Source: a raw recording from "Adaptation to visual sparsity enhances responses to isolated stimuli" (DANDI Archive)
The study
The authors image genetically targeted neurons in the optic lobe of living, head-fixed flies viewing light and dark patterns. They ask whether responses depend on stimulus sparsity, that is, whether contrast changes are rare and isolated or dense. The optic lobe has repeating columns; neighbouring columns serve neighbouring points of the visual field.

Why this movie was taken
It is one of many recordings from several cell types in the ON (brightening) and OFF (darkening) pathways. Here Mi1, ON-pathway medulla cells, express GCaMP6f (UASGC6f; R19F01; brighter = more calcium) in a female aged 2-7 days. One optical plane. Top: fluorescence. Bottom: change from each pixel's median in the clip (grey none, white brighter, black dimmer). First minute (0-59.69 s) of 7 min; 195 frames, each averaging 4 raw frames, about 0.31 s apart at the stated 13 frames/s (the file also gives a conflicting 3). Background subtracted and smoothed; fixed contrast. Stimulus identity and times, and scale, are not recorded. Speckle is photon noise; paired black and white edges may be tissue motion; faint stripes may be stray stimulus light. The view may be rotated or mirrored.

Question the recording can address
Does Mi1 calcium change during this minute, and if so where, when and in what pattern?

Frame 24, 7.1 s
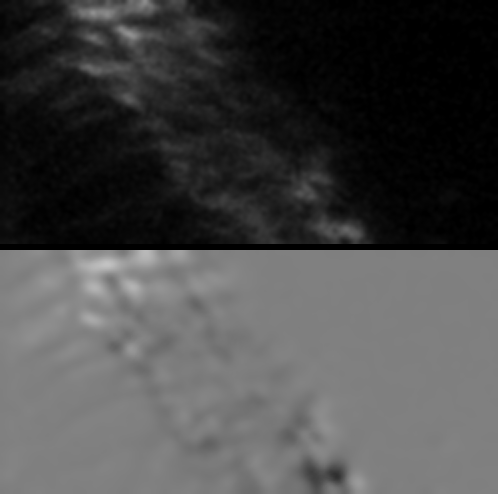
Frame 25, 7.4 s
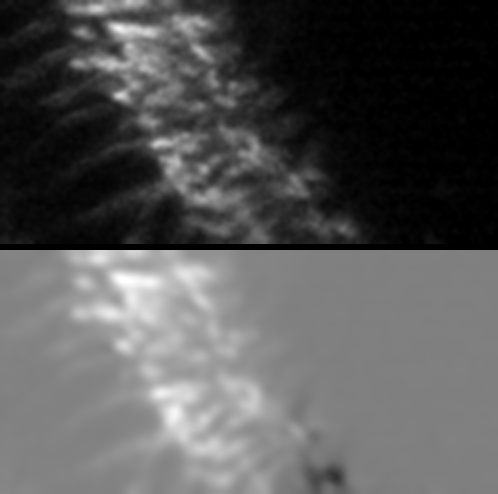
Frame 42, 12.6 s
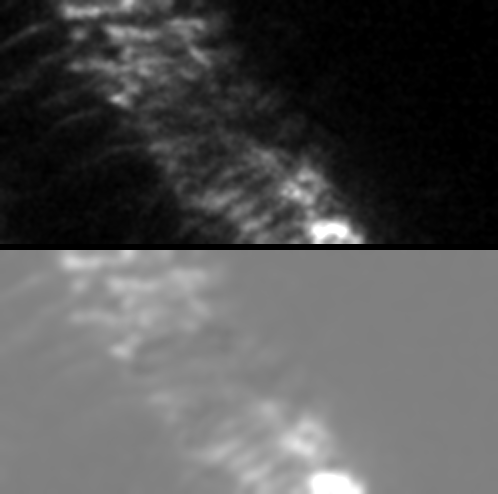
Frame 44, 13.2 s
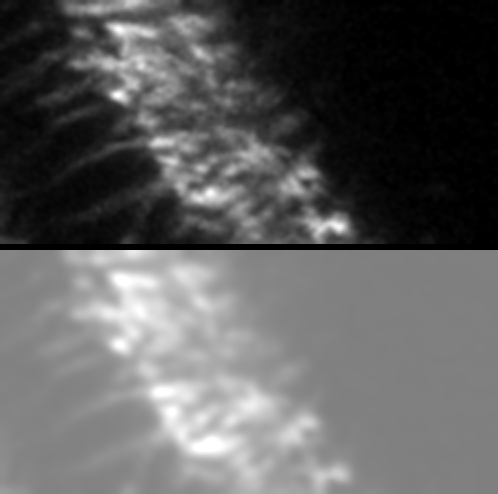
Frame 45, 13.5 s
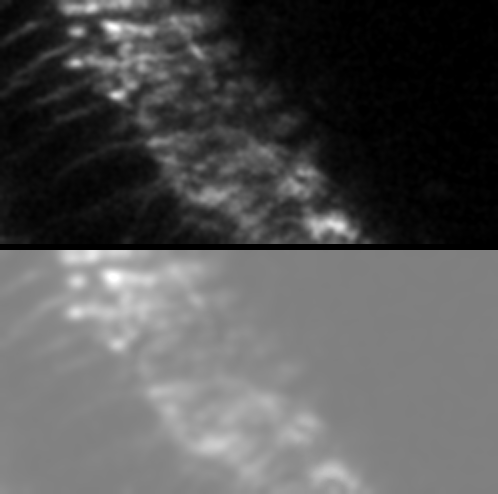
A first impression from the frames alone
Mi1 activity sweeps alternate in direction and repeat every 24.4 s. Seen: nine fronts pass from column to column in about 0.4-0.6 s, alternately from the neurite-rich end and from the far tip. Sweeps at about 7.5, 13.1, 19.9, 25.7 and 31.9 s recur in order one loop later. The gaps are also unequal in a repeating way, about 5.6, 6.8, 5.8 and 6.2 s. Inference: this is a looping visual stimulus moving back and forth, and the unequal gaps may show that the recorded columns view a point off the centre of its path. The background records no stimulus, so the calcium itself supplies its likely timing. Mi1 cells are not direction-selective individually in other work, so direction lies in the order of columns.

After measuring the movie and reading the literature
A moving stimulus sweeps through fly visual columns
In one fly, nine of nine bands of calcium activity cross the columns of the visual map in alternating directions about every 6.1 seconds, and a second fly keeps the same timetable, so they almost certainly follow a repeating moving pattern on the screen, although no record of the screen was available.

What could not be tested comes first: there is no stimulus log, no recording in darkness and only the first minute of each file, averaged to 0.31 s frames. The fronts are seen; their cause is inferred.

Mi1 cells tile the medulla, one per column, so an object crossing the fly's view should light neighbouring columns in turn. Nine of nine bands of calcium do cross the map, in about 0.4-0.6 s each, alternately from either end, and five of five recur four sweeps later, after 24.4-24.5 s. Two earlier events light the whole map nearly together, showing that the measure does not manufacture fronts. Movement, background light, duplicate frames and frame averaging do not account for it. Plane fits are poor for some sweeps.

A second Mi1 fly, rec_16123823, has nine of nine fronts at matching times with alternating signs, eight individually significant. Three other recordings, from Mi1 and Tm1, share another timetable. Spontaneous waves would not keep the same clock in separate animals. The L1 clip cannot count as absence, because fronts below 0.2 dF/F would be missed.

The first reader's account of the unequal gaps is half right. If a pattern moves one way and then back, columns away from the middle of its path see alternately short and long waits. The alternation grows steadily along the map in both flies. But it cannot explain why one long gap is about 6.8 s and the other about 6.3 s. In this fly the sweeps come as two strong, then two weak, and the weak pair is late. By peak timing the lag is 0.24 s, in 24 of 24 rows; by half-rise timing only 0.13 s. In the second fly it is 0.12-0.25 s depending on rows and method, and there the amplitudes overlap, with one 'strong' sweep no larger than weak ones. The grouping was chosen after looking, though it ranks first or second among 126 alternatives by both measures in this fly.

A light pattern in each direction, then a dark one, would explain a late weak pair, because an ON cell should answer a dark bar's trailing bright edge. No dip before the weak sweeps supports this. Contrast, width or start time would do as well.

The source abstract says early neurons respond positively to both polarities of sparse stimuli, but the paper could not be read. The nearest opened paper, PMC13211874, shows transient Mi1 responses to light and no column-by-column front in the passages read. This is an ordinary retinotopic response; what it adds is a likely stimulus timetable for files that lack one.

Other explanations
1. Spontaneous travelling waves. For: waves cross the map and there is no darkness control. Against: same times in a second animal, 24.4 s recurrence 5 of 5, alternation 9 of 9. About 2%.
2. Tissue motion, focus, scan or averaging artefact. For: one 6.2 px shift. Against: sweep-frame shifts near those elsewhere, changes of 1-3 fold, both directions, simulation shows no averaging bias. About 1%.
3. Stray stimulus light. For: background subtraction could hide uniform light. Against: off-tissue rise about 1 unit against tissue mean of about 1400. About 1%.
4. Gap inequality solely from the off-centre view. For: alternation scales with position. Against: cannot separate 6.8 from 6.3-6.4 s gaps. About 10%.
5. Weak pair differs in speed, contrast, width or start time, not polarity. For: no log, no dip before weak sweeps, amplitudes overlap in the second fly. Against: larger fall after weak sweeps in this fly; not clearly so in the second. About 40%.
6. Epoch lengths unequal by design. For: gaps repeat in another fly. Against: gaps change with row as a path predicts; a set start delay cannot be excluded. About 10%, overlapping with 5.

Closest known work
Nearest opened: PMC13211874 (passages only). GCaMP6f in Mi1, two-photon; transient rise to full-field light, then a plateau; moving ON and OFF edges shown to C2 and C3, which respond to ON edges without direction preference. Same: cell, indicator, ON transient. Differs: no Mi1 front crossing columns in passages read. What is left as new is only the schedule recovered from these files and a possible late weak pair.
PMC7069908 (opened, passages only): review; Mi1 is a fast band-pass cholinergic input to the centre of the T4 dendrite. Same: brief response. Differs: no population sweep.
PMC8371135 (opened, passages only): Mi1 in a circuit diagram; OFF-pathway inputs are the focus. Differs: no Mi1 sweep in passages read.
PMC5582866 (not opened, abstract): direction tuning of T4 and T5, downstream cells.
The sweep follows from retinotopy, stated in the record and established knowledge.

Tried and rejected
Plane fits in two dimensions: 450-710 px/s, R2 0.21-0.92, so the one-axis measure was kept. A leading dip before weak sweeps was sought and not seen. Half-rise timing nearly halves the weak lag in this fly (0.134 against 0.237 s), so a single 0.24 s value was dropped. The strong/weak grouping was chosen after looking; ranking it among all 126 sets of four gave 1, 2, 4, 7, 22 and 1 across measures. L1 null rejected as insensitive. A first motion check failed on invalid values and was rerun. Speed in degrees could not be derived.

